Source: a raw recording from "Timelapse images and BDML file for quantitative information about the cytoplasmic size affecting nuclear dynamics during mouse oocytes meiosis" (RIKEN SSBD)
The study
Mouse oocytes with normal, experimentally halved or experimentally doubled cytoplasm were followed through meiosis I by 3D confocal time-lapse, to test whether and how cytoplasm size matters for the acentrosomal spindle and for chromosome alignment.

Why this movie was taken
It is one of several recordings of live oocytes listed as having doubled cytoplasm. Magenta is chromosomes (H2B-mCherry); green is microtubule-organising centres, MTOCs (mNeonGreen-Cep192). The label names are inferred from companion recordings. The spindle is unlabelled and may lie side-on, tilted or end-on. The field is 53 µm wide (0.133 µm per pixel), centred on the chromosomes and smaller than the cell. There are 94 frames; the interval is not recorded (other recordings in the study use 3 or 5 min, which would give about 279 or 465 min in total), nor is the time of nuclear envelope breakdown. Each frame is a maximum projection of 28 planes 1 µm apart, so depth is lost, with fixed contrast per channel. File names indicate top-hat filtering and registration, so cytoplasm and overall drift are not shown. Sudden dimming may be loss of focus.

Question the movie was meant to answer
In an oocyte with doubled cytoplasm, how do the number, shape and position of the MTOCs and the arrangement of the chromosomes change, if at all, during meiosis I?

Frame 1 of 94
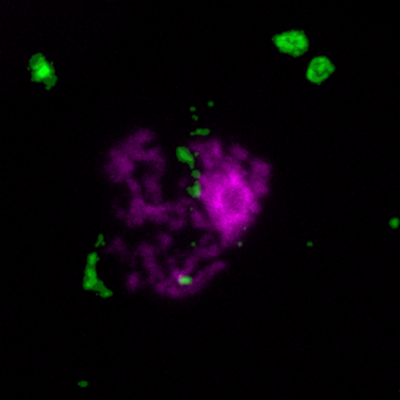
A mouse oocyte has no centrioles, so it builds its first meiotic spindle from many acentriolar MTOCs, which carry Cep192, a scaffold for microtubule nucleation. In normal-sized oocytes, nuclear MTOCs are known to loosen and stretch over the nuclear envelope, then fragment around its breakdown. The pieces gather among microtubules organised around the chromosomes and are sorted to two poles, while paired homologues (bivalents) are pulled to the equator. Doubling the cytoplasm tests whether this still works when the same chromosomes sit in twice the volume, probably with extra MTOCs if the volume came from a second oocyte.

The oocyte appears to be in late prophase I, before or right around envelope breakdown. Its H2B-labelled chromatin still forms threads and patches over a roughly 22 µm, nucleus-sized territory, with the densest part ringing a dark core, probably the nucleolus; no compact individual bivalents are resolved. The MTOCs are already uneven: an elongated one bends along the territory's lower edge and a broken chain crosses it, consistent with stretching and fragmentation on the nuclear surface, although projection hides their depth. Three large, compact MTOCs, two with hollow-looking texture, lie well away in the cytoplasm and have yet to join. There is no sign of two poles.

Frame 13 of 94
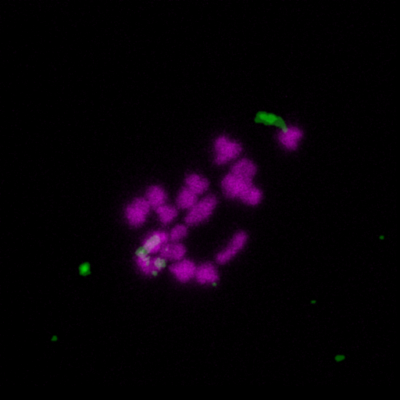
The oocyte has entered prometaphase, and its MTOCs are sorting into two groups while the chromosomes remain unaligned. By frame 3 the nucleolus-like core has gone and the chromatin has condensed into threads, placing envelope breakdown probably just after frame 1. The bivalents shorten and gather into a cluster 13–16 µm across by frame 7, probably drawn together by actin or early microtubules.

MTOC groups flank the chromosomes from frame 3, and after frame 7 their projected separation roughly doubles, from 12 to 24 µm. The bivalents disperse along the same axis, with one staying beside the upper MTOC. This fits an elongating, bipolarising spindle that carries chromosomes poleward before stable attachments bring them to the equator, although a change in tilt could exaggerate the stretch.

From frame 8 a small MTOC separates from the lower group and moves outward, lying about 9 µm beyond it by frame 13, while the rest still overlap the bivalents. Fragmentation therefore seems to continue after envelope breakdown, as is known in normal-sized oocytes, where kinesin-5 drives it (PMC4501430).

The large cytoplasmic MTOCs grow ragged, then leave the field without joining. They are probably loosening as meiosis resumes, and in this enlarged cell may lie too far away to be captured yet.

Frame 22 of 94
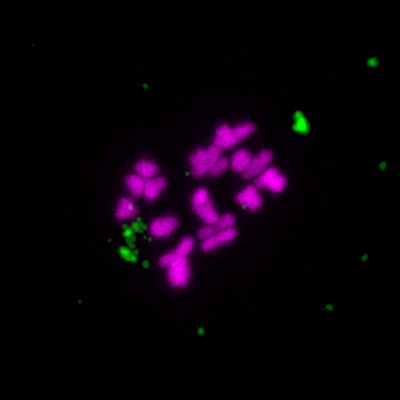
The spindle is now clearly bipolar in its MTOC layout, but its poles are unequal and the chromosomes have not aligned. The upper pole's Cep192 ribbon contracts into one compact MTOC, while the lower MTOCs move from among the bivalents to their outer edge as a loose chain of small foci. The poles separate only slightly, from about 24 to 27 µm in projection, so elongation has slowed. Sorting probably reflects kinesin-5 sliding antiparallel microtubules apart and dynein gathering MTOCs.

The MTOC that had separated from the lower group rejoins it by frame 19, closing a gap of about 9 µm as it moves back in and the group moves out to meet it. This is regrouping of a piece that came from the spindle, so it does not show that cytoplasmic MTOCs can be captured. Other foci remain scattered, including a few among the bivalents.

The stray bivalent stays with the upper MTOC through frame 19, then by frame 21 has rejoined the main group, probably by congression. Several rod-like bivalents now lie roughly along the pole-to-pole axis, which suggests tension from both sides, but a subgroup still sits near the lower pole and no plate has formed.

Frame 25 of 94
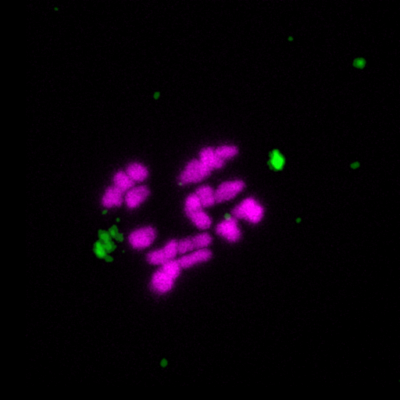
The MTOCs keep consolidating, while the bivalents remain unaligned. The lower pole's loose chain of Cep192 foci draws into a tighter clump, roughly 7 to 5 µm across, and the upper MTOC rounds up, probably through continued clustering by dynein and other minus-end-directed motors. Projected pole separation falls slightly, from about 27 to 25 µm, as the axis rotates; elongation seems to have paused, though a change in tilt could account for the shortening.

One bivalent near the upper pole swings closer to the pole-to-pole axis, joining other rods that already lie that way, as expected if its homologues are being pulled toward opposite poles. Four bivalents still sit beside the lower pole and one in front of it, so congression is incomplete. A Cep192 focus also persists among the bivalents closer to the upper pole.

Capture is not universal: a cytoplasmic MTOC beyond the upper pole ends farther from it, about 17 rather than 12 µm away.

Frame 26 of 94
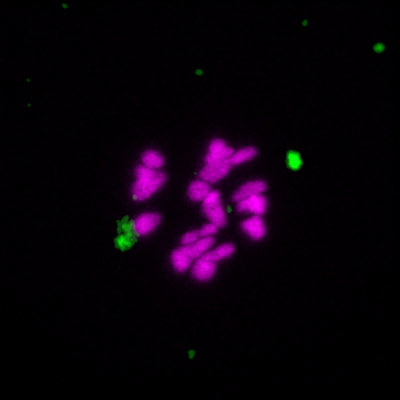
The spindle keeps the same bipolar layout while individual bivalents shift, as expected in prometaphase when kinetochore attachments are still being made and corrected. The poles stay about 24–25 µm apart in projection, so the pause in elongation continues. Relative to the poles, the bivalent lying in front of the lower MTOC moves closer to it, from about 5 to 3 µm, while a bulky bivalent on the outer flank appears to move roughly 3 µm toward the middle. Such opposing movements probably reflect poleward pulling through one-sided attachment and congression, respectively, although tilt could contribute.

The main group has narrowed only slightly along the axis, and the neighbouring cluster stays beside the lower pole, so there is still no plate. The Cep192 focus among the bivalents remains unsorted. The cytoplasmic MTOC beyond the upper pole is farther away, at about 19 µm; two other foci vanish from view without visibly joining a pole, so their loss is not evidence of capture.

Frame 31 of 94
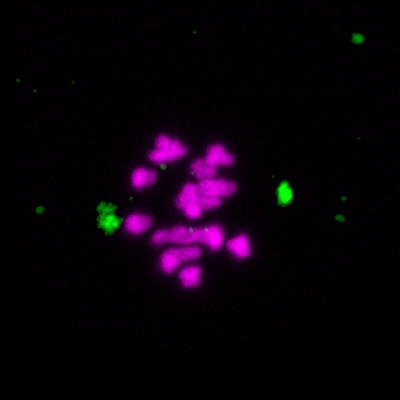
The bivalents are beginning to congress, although the oocyte is still in prometaphase. Those nearest the upper pole move inward: most now lie about 14–15 µm from the lower pole along the spindle axis, compared with 16–18 µm before, and one remains outside. Part of the cluster beside the lower pole also shifts inward, from about 6–7 to 9 µm, leaving a bivalent behind. Another remains in front of that pole, 3–4 µm away, perhaps through one-sided attachment.

The pole-to-pole axis rotates by about 15°, and many rod-like bivalents turn with it, suggesting mechanical coupling to the spindle. Pole separation holds near 24 µm, so elongation remains paused and tilt is less likely to explain all the inward movement.

The lower pole remains a ragged clump of Cep192 foci opposite one compact MTOC. Central Cep192 stays unsorted, now as two foci near the equator, and another focus moves inward with the side cluster, perhaps held by kinetochore microtubules. The cytoplasmic MTOC beyond the upper pole recedes to about 23 µm, still uncaptured.

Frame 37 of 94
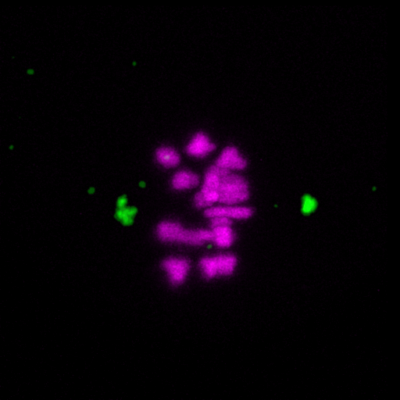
The bivalents continue to congress, and a loose plate is starting to form, but alignment is one-sided. The bivalent left outside near the compact, formerly upper, pole moves about 4 µm inward to join the band near the equator. Several rods there now lie side by side along the spindle axis, the longest about 6–7 µm, as expected for bivalents under tension from both poles.

The stragglers all lie toward the ragged, formerly lower, pole. The bivalent that sat in front of it advances from about 4 to 7–8 µm away, then appears to slip back to about 6 µm, probably through attachments still being corrected. One neighbour moves inward, while another stays 5–6 µm from the pole.

The poles hold 23–25 µm apart, so alignment improves without net elongation. Small cytoplasmic Cep192 foci come within 5–6 µm of the ragged pole, one of them from about 9 µm, but none merges, so capture is possible and not shown. A focus persists near the equator and another with the side bivalents, still unsorted; the large cytoplasmic MTOC leaves the field uncaptured.

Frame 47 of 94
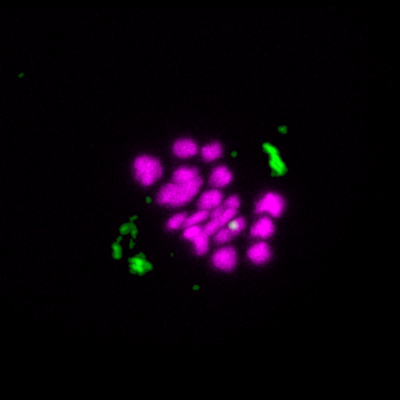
The bivalents briefly draw closer to a plate and then spread again, so alignment is still not secured. A bivalent lagging toward the ragged pole stays about 8 µm from it until frame 42, then rejoins the others by frame 44, while a rod displaced toward the compact pole moves back, leaving an irregular band across the spindle. By frame 47, three bivalents lie off the equator on the compact pole's side. This may reflect attachments still being corrected, but projected pole separation falls from about 25 to 22–23 µm, so a tilting plate could explain much of the spread.

The axis turns about 30°, carrying the central rods with it. Both poles broaden across this axis: the compact MTOC becomes a 5 µm bar and the ragged one opens into a partial ring, consistent with a barrel-shaped spindle with wide poles.

A cytoplasmic Cep192 focus appears to approach the compact pole, from about 13 to 4 µm, suggesting capture there, whereas the one that had neared the ragged pole drifts back out to 11–13 µm by frame 43. A bright focus appears about 5 µm from the compact pole at frame 44, on that pole's side of the bivalents, and overlaps a central rod by frame 47. The spindle tilts over the same frames, so this may be foreshortening of a focus lying at another depth and not a return to the chromosomes.

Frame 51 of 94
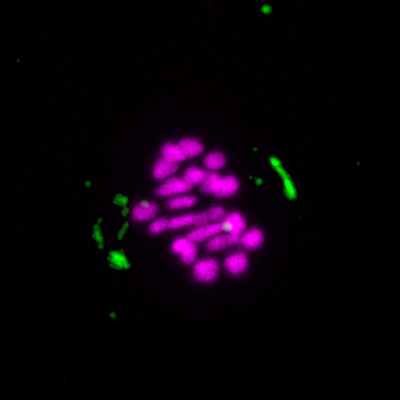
The bivalents are lining up along the spindle, yet the oocyte is still in prometaphase because the plate has not tightened. The axis turns another 10–15° and the central rods turn with it, ending as a nearly parallel array, consistent with homologues under tension between opposite poles.

On the compact pole's side, the outermost bivalent moves back toward the band, from about 19 to 15–16 µm from the ragged pole, while its two neighbours stay off-centre. Another bivalent separates from the band by frame 49 and lies about 5 µm from the ragged pole, probably pulled poleward through an uncorrected attachment, though tilt may have uncovered it. A Cep192 focus overlaps it in projection; the focus over the central rods persists too.

The poles stay 23–24 µm apart. The compact bar lengthens to about 6 µm, possibly absorbing the focus that had approached it, while small foci remain 3–4 µm inside it. The ragged pole stays fragmented, and a cytoplasmic MTOC entering the field remains over 20 µm from the compact pole.

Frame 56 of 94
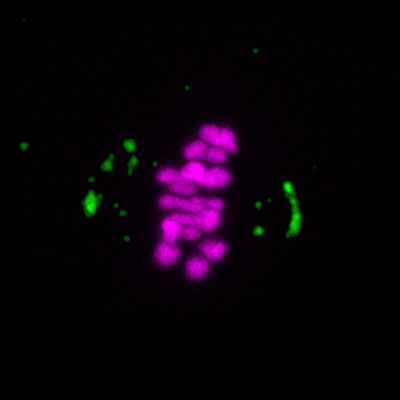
The oocyte is now approaching metaphase I: its bivalents draw into a recognisable plate. Their spread along the spindle axis falls from about 16 to 11 µm. The bivalent lagging near the ragged pole rejoins the others by frame 54, and those off-centre toward the compact pole end nearer the equator. This fits maturing two-sided attachment and congression, although a more side-on spindle could account for part of the narrowing. The axis and central rods turn together by about 20°.

The Cep192 focus over the central rods emerges on the compact pole's side after frame 53, and its projected gap to that pole closes from about 9 to 4–5 µm. It ends close to where it lay at frame 44, when the poles were also about 25 µm apart. Its overlap with the rods in between was therefore probably mostly foreshortening in a tilted spindle, so it need never have been trapped among the chromosomes; some poleward transport cannot be excluded.

Both poles stay wide: the compact bar lengthens to about 7 µm, while the ragged pole remains scattered over 10 µm or more. Pole separation rises modestly, to about 25–26 µm, which may be renewed elongation or reduced tilt. No homologues have separated.

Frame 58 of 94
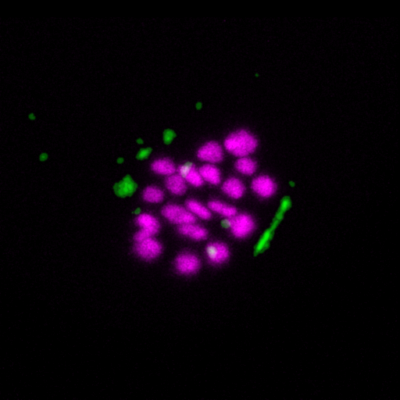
The spindle is most likely tipping toward the viewing axis, not losing its alignment. Over two frames, projected pole separation falls from about 27 to 20 µm, the bivalents spread along the axis from about 11 to 17 µm, and most rods shorten into rounder profiles. Together these match a wide, roughly 20 µm plate tilting by about 40°, although some real shortening or loosening cannot be excluded.

The oblique view resolves about 19 chromosome bodies, close to the mouse's 20 bivalents, so homologues evidently remain paired and anaphase has not begun. Their dispersal across a broad plate probably reflects a wide spindle.

Cep192 foci from inside both poles now overlap the bivalents. They move with the tilt, so this is probably foreshortening rather than return to the chromosomes. The compact pole's MTOC remains a continuous bar, now about 8.5 µm long, opposite the fragmented ragged pole; their structural asymmetry persists as the spindle reorients.

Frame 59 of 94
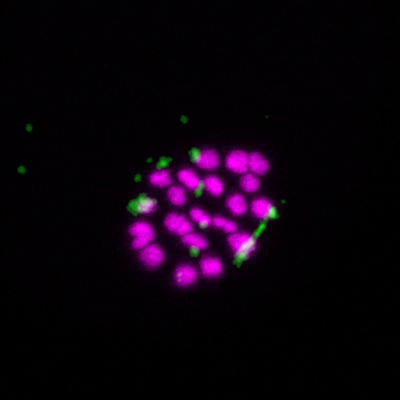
The spindle is tipping further toward the viewing axis, so its plate is now seen almost face-on. Projected pole separation falls from about 20 to 15–16 µm, while the bivalents fill a roughly circular territory 18–20 µm across. Relative to them, Cep192 bodies of the two poles shift in opposite directions, as expected if they lie at opposite depths. A spindle collapsing in length is therefore less likely.

The bulky body at the plate's edge resolves into two, giving about 20 chromosome bodies. This matches the full set of mouse bivalents and supports a still-paired, pre-anaphase state.

Two foci that I described as lying inside the compact pole keep their 6–9 µm offset from its 8.5 µm bar despite the foreshortening. They are probably spread across a broad pole, meaning the "bar" is only part of it. Both small cytoplasmic MTOCs beyond the ragged pole remain uncaptured; one ends farther away.

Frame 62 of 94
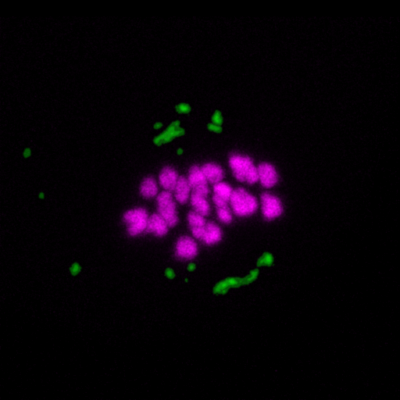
The spindle rocks back toward a side-on view, which confirms that it had tipped rather than collapsed. Little changes until frame 60. By frame 62, projected pole separation recovers from about 15–16 to 20–22 µm, while the bivalents' spread along the axis narrows from 18–20 to about 12–13 µm, leaving a loose band roughly 21 µm wide. So fast a reversal suits a rigid body rotating better than bivalents scattering and realigning. The spindle may be weakly anchored, but the movie cannot tell whether the large cytoplasm is the reason.

The Cep192 foci that overlapped the bivalents now lie clear of them on both sides. Those offset from the compact pole's bar sit level with it, so this pole is about 13 µm wide, supporting a broad, barrel-like spindle. One small focus remains between the ragged pole and the band.

One bivalent protrudes toward the compact pole, within 3 µm of its small foci in projection, so alignment is still imperfect. No homologue separation is visible, and a cytoplasmic MTOC about 12 µm from that pole remains uncaptured.

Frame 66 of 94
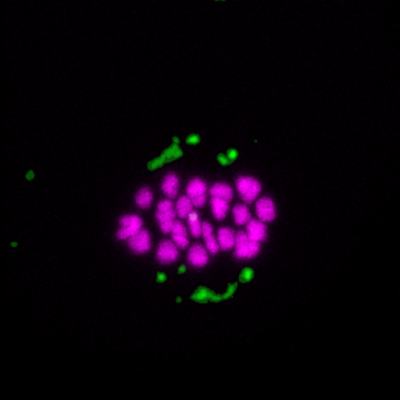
The spindle swings through a nearly side-on view and tips again, which gives the clearest evidence so far that this oocyte is at or near metaphase I. At frame 64 the poles are about 25 µm apart and the bivalents form a plate roughly 21 µm wide but only 9–10 µm thick, with parallel rods along the axis. The bivalent that protruded toward the compact pole is back in the band. By frame 66, pole separation falls to about 19 µm and around 20 bodies reappear, as a tilt of about 40° would produce; homologues have not separated.

The names "compact" and "ragged" now exaggerate the asymmetry: both poles are broad arcs of bars and foci, about 13 and 11 µm wide.

A Cep192 focus overlaps the bivalents from frame 63, probably the one formerly between the ragged pole and the band, so sorting is unfinished, although contact is unproven. The cytoplasmic MTOC near the compact pole disappears after frame 64 without visibly joining it.

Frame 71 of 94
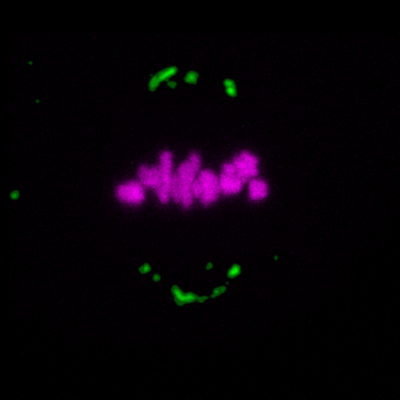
The oocyte has now reached a convincing metaphase I. After staying tipped through frame 68, the spindle swings to its most side-on view so far: by frame 71 the poles stand about 27–28 µm apart, up from 19 µm, and the bivalents form a plate 20 µm wide but only about 8 µm thick. Rotation explains most of this, and the separation only matches the widest seen in early prometaphase, so net elongation is not shown. Parallel rods of 7–8 µm span the plate, as expected under tension from both poles. No homologues have separated, although the plate stays slightly wavy.

The Cep192 focus that overlapped the bivalents leaves them on the compact pole's side from frame 69 and ends 7–8 µm clear of the plate, level with that pole's outer foci. At frame 64, also near side-on, it lay over the middle of the plate; at frame 71 it lies about 11 µm from it. If it is the same focus, tilt alone cannot account for that shift, so a delayed MTOC was probably carried poleward along spindle microtubules.

Both poles remain broad, fragmented arcs, about 12 and 13 µm wide. A cytoplasmic MTOC to one side of the plate remains uncaptured.

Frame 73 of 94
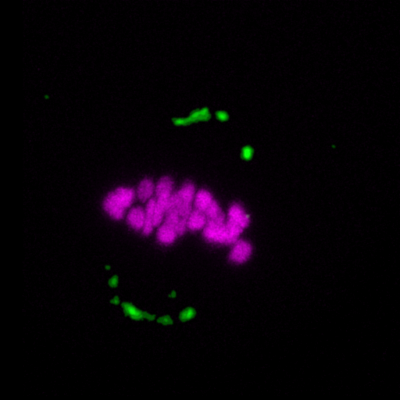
The metaphase I spindle turns as one unit and tips slightly away from side-on, without visible loss of bipolarity or alignment. The pole-to-pole axis and bivalent plate rotate together by about 15–18°, as expected when kinetochore fibres couple the chromosomes to both poles. Projected pole separation falls from about 28 to 26 µm and the plate thickens from about 8 to 9 µm, while several rods resolve into shorter, overlapping profiles. A tilt of about 20° explains this, so the wider separation at frame 71 was probably mostly a favourable view. The bivalent now protruding at the plate's edge lies only 2–3 µm off the equator once rotation is allowed for, so it is weak evidence of misalignment.

The plate stays about 21 µm wide and midway between the poles, with no homologue separation. Both poles keep their 11–13 µm arcs. A faint Cep192 focus overlaps the edge bivalents, though contact is unproven; the cytoplasmic MTOC beside the plate leaves the field uncaptured.

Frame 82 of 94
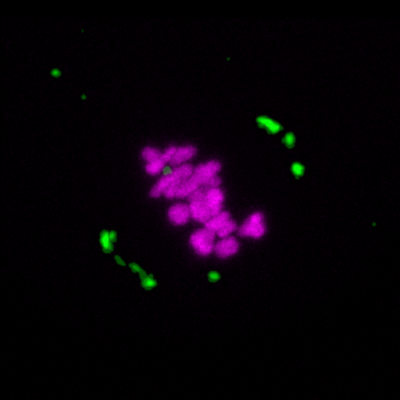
The oocyte holds its metaphase I arrangement while the spindle swings and then settles. The pole-to-pole axis turns by about 30°, nearly all by frame 77, carrying the plate and its parallel rods with it. Pole separation dips to about 23 µm at frame 75, where the plate opens into separate bodies, then returns to 25–27 µm, so this was another brief tilt rather than a length change.

The plate stays midway between the poles, but one bivalent at its edge remains about 3 µm toward the ragged pole from frame 77 onward. Its persistence in a near side-on view suggests mild misalignment, perhaps unbalanced pulling. No homologues have separated.

Both MTOC arcs narrow from about 11–12 to 9–10 µm, and the compact pole's foci form fewer, longer pieces, probably by further clustering, although superposition could contribute. At frame 82, Cep192 foci appear suddenly over the plate, beside it and in the cytoplasm; they probably entered the imaged depth, and nothing shows the poles shedding them.

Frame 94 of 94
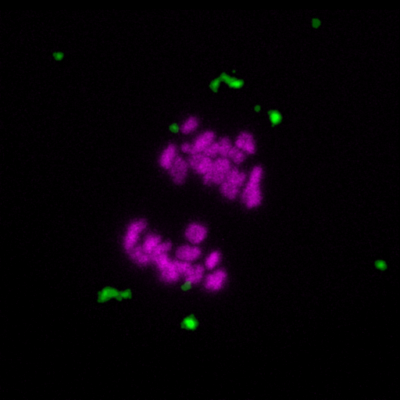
The oocyte enters anaphase I: chromosome bodies begin to split within the plate at frame 93, and by frame 94 two sets lie about 13 µm apart. APC/C has probably activated separase, cutting arm cohesin while protected centromeric cohesin keeps sisters paired. Each set's centre now lies roughly 7–10 µm from its pole, against about 12 µm before, while the poles separate from about 25 to 31 µm in projection. This fits poleward movement plus spindle elongation, although tilt may contribute.

Until frame 92 the spindle turned about 30° as a unit, and the bivalent off the equator since frame 77 rejoined the plate, so that misalignment was corrected. One chromosome in the compact pole's set and a rod in the other trail slightly, but none is stranded mid-spindle; exact segregation cannot be counted.

MTOC sorting continued through metaphase. A Cep192 focus over the plate at frame 83 moved from about 2 to 10 µm toward the compact pole by frame 86 and met its foci by frame 88, while the poles stayed 27–29 µm apart, so tilt is an unlikely cause. A large cytoplasmic MTOC crossed the field's edge in frames 85–89 without joining. Both poles stay broad. Other work links large cytoplasm to faulty acentrosomal spindles and a weaker checkpoint (PMC12800424); here division still proceeds.

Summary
Without centrioles, this oocyte organises its spindle from Cep192-bearing MTOCs, while microtubule forces sort MTOCs to two poles and bivalents to the equator. True times are unknown; the ranges assume 3 or 5 min per frame.

Envelope breakdown probably followed frame 1. The chromatin condensed, and by frame 13 (36–60 min) MTOCs flanked it as the poles separated from 12 to 24 µm. Bivalents then congressed slowly and often reversed: a loose band by frame 37 (108–180 min), a recognisable plate by frame 56 (165–275 min), and convincing metaphase I by frame 71 (210–350 min). The whole spindle repeatedly turned and tipped, which made the plate seem to loosen and some MTOCs seem to lie among the chromosomes. Homologues began to part at frame 93 and by frame 94 (279 or 465 min) formed two sets about 13 µm apart with no chromosome stranded between them. The movie does not show microtubules, kinetochores, cohesin or checkpoint activity, so forces and regulation are inferred.

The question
Partly answered. Around 20 Cep192 bodies were visible at frame 1, 12 at frame 26, 18 at frame 56, 13 at frame 66 and 11 at frame 94. This approximate count does not fall steadily, because bodies merge, fragment, overlap and leave the imaged volume. MTOCs changed from scattered ribbons and clumps to two unequal poles (frame 26), then broad arcs of bars and foci (frames 56–71), with fewer, larger pieces by frames 88–94. Bivalents went from dispersed (frame 26) to a plate about 20 µm wide (frames 64–71), then separated (frame 94).

A size effect is suggested, not shown. In near side-on metaphase views the poles here were about 10–13 µm wide, and two other doubled oocytes also had broad poles, whereas the one fusion control in the deposit had poles about 5–8 µm wide at a similar pole separation, 24–26 µm. One control is too few, and no halved oocyte was compared.

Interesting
1. *The poles matured unequally.* One stayed a single compact MTOC or bar while the other remained fragmented (frames 22–58), and stragglers mostly lay toward the fragmented pole (frames 26–37). By metaphase both were broad arcs. Blocking MTOC fragmentation in normal-sized oocytes also gives asymmetric spindles and delays congression (PMC4501430), so uneven MTOC inheritance may unbalance chromosome capture. The asymmetry is clear, the link weak. Test: ablate MTOCs at one pole and track kinetochores in 3D.

2. *The spindle rocked as a unit.* It tipped by roughly 40–55° and recovered within a few frames (56–64), then turned again in metaphase. The control spindle also tipped from side-on to nearly end-on, so rocking is not specific to doubled cytoplasm. I am fairly confident of the rotation, not its cause. Test: track poles in 3D with cortex and actin labelled, across cell sizes and after actin disruption.

3. *MTOC sorting ran late and stayed incomplete.* A focus moved from over the plate to the compact pole between frames 83 and 88, with the poles 27–29 µm apart throughout, and another probably did so between frames 64 and 71. Yet other foci remained away from the spindle at anaphase (frame 94). Capture may have limited range. The late movement is clear; the origin of each focus is not. Test: image the whole cell, photolabel MTOCs, and compare capture distances after inhibiting dynein.

